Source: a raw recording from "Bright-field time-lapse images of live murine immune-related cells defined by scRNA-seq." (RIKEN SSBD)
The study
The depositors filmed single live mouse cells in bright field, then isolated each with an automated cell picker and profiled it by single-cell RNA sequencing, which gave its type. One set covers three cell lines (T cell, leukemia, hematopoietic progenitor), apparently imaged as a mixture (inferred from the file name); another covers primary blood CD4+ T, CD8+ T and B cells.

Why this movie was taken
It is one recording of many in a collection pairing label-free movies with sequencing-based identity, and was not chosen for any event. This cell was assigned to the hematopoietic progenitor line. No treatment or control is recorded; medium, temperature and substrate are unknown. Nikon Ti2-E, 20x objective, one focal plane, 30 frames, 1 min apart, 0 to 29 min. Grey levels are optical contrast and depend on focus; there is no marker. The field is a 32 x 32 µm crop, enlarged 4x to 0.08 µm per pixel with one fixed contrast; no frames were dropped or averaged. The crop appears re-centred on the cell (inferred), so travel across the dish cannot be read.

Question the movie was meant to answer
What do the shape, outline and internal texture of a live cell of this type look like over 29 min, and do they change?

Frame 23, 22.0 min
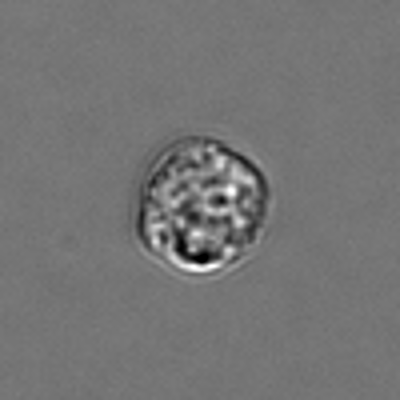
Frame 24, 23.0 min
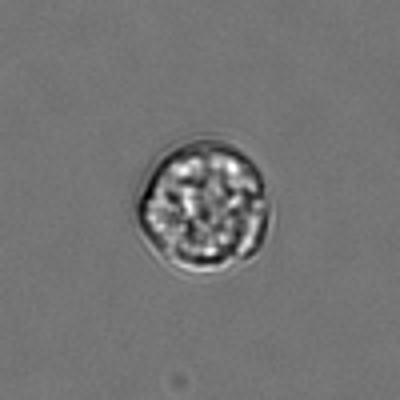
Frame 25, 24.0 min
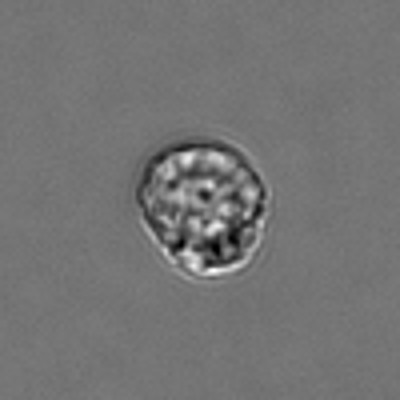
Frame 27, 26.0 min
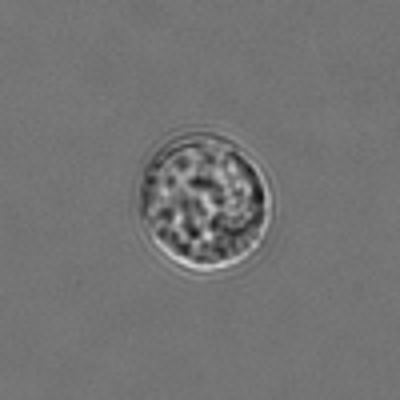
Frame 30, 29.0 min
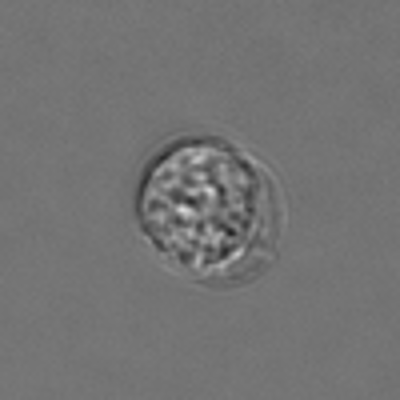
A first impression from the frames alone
A granule-free skirt grows over successive minutes at the end, unlike earlier bulges. Frames: a faint outer margin appears at the lower right at 27 min, reaches about 2 µm below and to the lower right at 28, and by 29 also runs up the right flank, 2–2.5 µm out. Faint inner ridges meet at a lower right corner, and the old body border stays visible at its base. Earlier bulges mostly came and went between frames; this one enlarges in two steps and is largest in the last frame. Knowledge: a single bleb normally stops swelling within tens of seconds, so minutes of growth suits a thin actin-driven lamella or several blebs added in turn. Inference: a normally rounded, weakly attached progenitor may be starting to spread or polarise, or an early injury response may be beginning. A switch from many brief, unplaced bulges to one sustained, sided protrusion would be the main event of the movie.

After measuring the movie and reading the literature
Blood progenitor puts out a clear fringe
In the last three of 30 frames, one mostly round mouse blood-progenitor cell gains a pale, granule-free fringe on its right side; a thin crawling sheet is the likeliest cause, but no test made here can tell it from a broad bleb.

The tests that would settle what this fringe is, an actin or membrane reporter, faster frames, a focus series, a death dye, or later frames, cannot be run on this record. What follows concerns one cell and 3 of its 30 frames.

For 27 frames the progenitor is round and granular, its edge bulging here and there. At 27-29 min a pale, granule-free band lies outside the granular body on the right and lower right, with fine ridges and a corner at the end. Scaled to each frame's own contrast, its area in that sector is 3.5, 4.6 and 7.2 um2, against at most 2.9 before and 0-0.5 on the opposite side; it survives return to native pixels. A fixed threshold gave 4.5, 17.2 and 15.8 um2, but part of that was a general loss of contrast.

Several measurements cut the first reading down. Lower-right width goes 2.79, 2.30, 2.67 um, and only the right flank rises steadily, 1.80 to 2.71. Enclosed area stays within the earlier range. Frames 17, 22 and 25 stick out further from a fitted circle. The right/left contrast ratio is matched by frames 2 and 4. Thus one side becomes clear; the cell does not push out exceptionally. Focus drifts, but seven frames with a matching rim level lack the band. Rolling of the cell and the end of the record remain limits.

Among 5 other movies, 2 show pale sheets by eye: 1 of 3 progenitor and 1 of 1 leukemia. In progenitor plate2_96 the sheet is larger, has a tail opposite, and is absent at frame 7 and present again at 8. So at least one cell of this line makes such sheets, and they can come and go within a minute; three successive frames do not prove steady growth. None of the 5 shows the same late onset in a round cell.

I infer a thin lamella or the start of polarisation at about 55%, a broad bleb or blebs in turn at 28%, injury at 10% (the last two frames have the lowest interior contrast), and an optical cause at 7%. A lasting switch of behaviour is not shown.

The nearest paper opened, PMC2794375, reports human CD34+ progenitors polarising in culture with an actin leading edge; switching between blebs and sheets is reviewed in PMC3989058. No paper for the dataset was found. What is left as new is one unlabelled example in a mouse line cell.

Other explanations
1) One broad bleb or several in turn: 28%. For: small protrusions at other times (frames 11, 15); the old body border persists at the base; position changes from 28 to 30. Against: ridges and a corner rather than a smooth dome. Undecidable at one frame per minute. 2) Early injury or a blister: 10%. For: interior contrast is lowest in frames 29-30 (SD 27.8, 27.4 against 31.4-44.1 earlier); necrotic blisters are reported in injured U937 cells (PMC3720895). Against: no swelling beyond the earlier range, body edge still sharp, polarised plate2_96 has a similar interior SD (median 31.8); the cell was later sequenced (record), which only makes gross lysis unlikely. No dye, so untested. 3) Focus or height change revealing a sheet already there, or fringe: 7%. For: the rim goes from bright to dark over the movie and contrast falls at the end; contrast scaling cuts the band from 15.8 to 7.6 um2 in frame 30. Against: frames 16-21 and 27 match the left rim level (-12.1 to -17.8 against -12.5 to -16.4) but have at most 1.6 um2 of band at fixed threshold and at most 0.4 um2 in the right sector when scaled; the opposite sector stays at 0-0.5 um2. The match is on rim level only; interior contrast is not matched.

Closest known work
NEAREST: PMC2794375 (opened, passages): human cord-blood CD34+ stem/progenitor cells polarise on cultivation, with actin at a leading edge, a uropod behind, and live imaging; it also says cells switch from spherical to polarised on polarisation cues. Same: round hematopoietic progenitors becoming sided with a leading edge. Differs: human primary cells, stained or transfected, attention on the uropod; here one mouse line cell, unlabelled, with no marker. What is left as new is only the instance. Others: PMC2808253 (opened, passages), T-cell line with lamellipodium and uropod, nocodazole shifts it to blebbing. PMC5010735 (opened, passages), zebrafish mesendoderm progenitors alternate blebs and actin-rich protrusions with runs of about 5 min and tumbles of about 3 min; different tissue and species. PMC3989058 (opened, passages), review: cells switch between or combine blebs and lamellipodia. PMC3720895 (opened, passages), swelling and necrotic blisters in electrically injured U937 cells, the injury rival. PMC4649139 (not opened, abstract), progenitors remain motile after transplantation.

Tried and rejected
Projection and processing: the source is a single focal plane, not a projection, and no frames were averaged or dropped (record). Bicubic 4x enlargement: the band survives averaging back to 100 x 100 px, although 2 um is only about 6 native pixels and the ridges are near the resolution limit. Fixed contrast: no change of display scale; consecutive frames differ by 4.25-6.71 grey levels, so no repeats. Re-centred crop: it hides travel, so a band that leads motion cannot be recognised; rolling of the cell could bring a pale side into view and is not excluded. Excerpt: the record ends at 29 min, so 'largest in the last frame' is partly an end effect. Rejected: 'the outline grows strikingly'; the fixed-threshold jump to 17.2 um2 as a size of the band (inflated by contrast loss); sector amplitudes and the right/left ratio as decisive. The fixed-threshold area finds visible sheets in plate2_96 but also scores high in plate15_96 (2.2-26.8, dim left rim) and plate15_55 (0.7-17.8, neighbour and debris), so between-movie statements rest on viewing. plate2_96 from frame 12 on was excluded: the crop lands on touching cells. A check saturated and was not used.

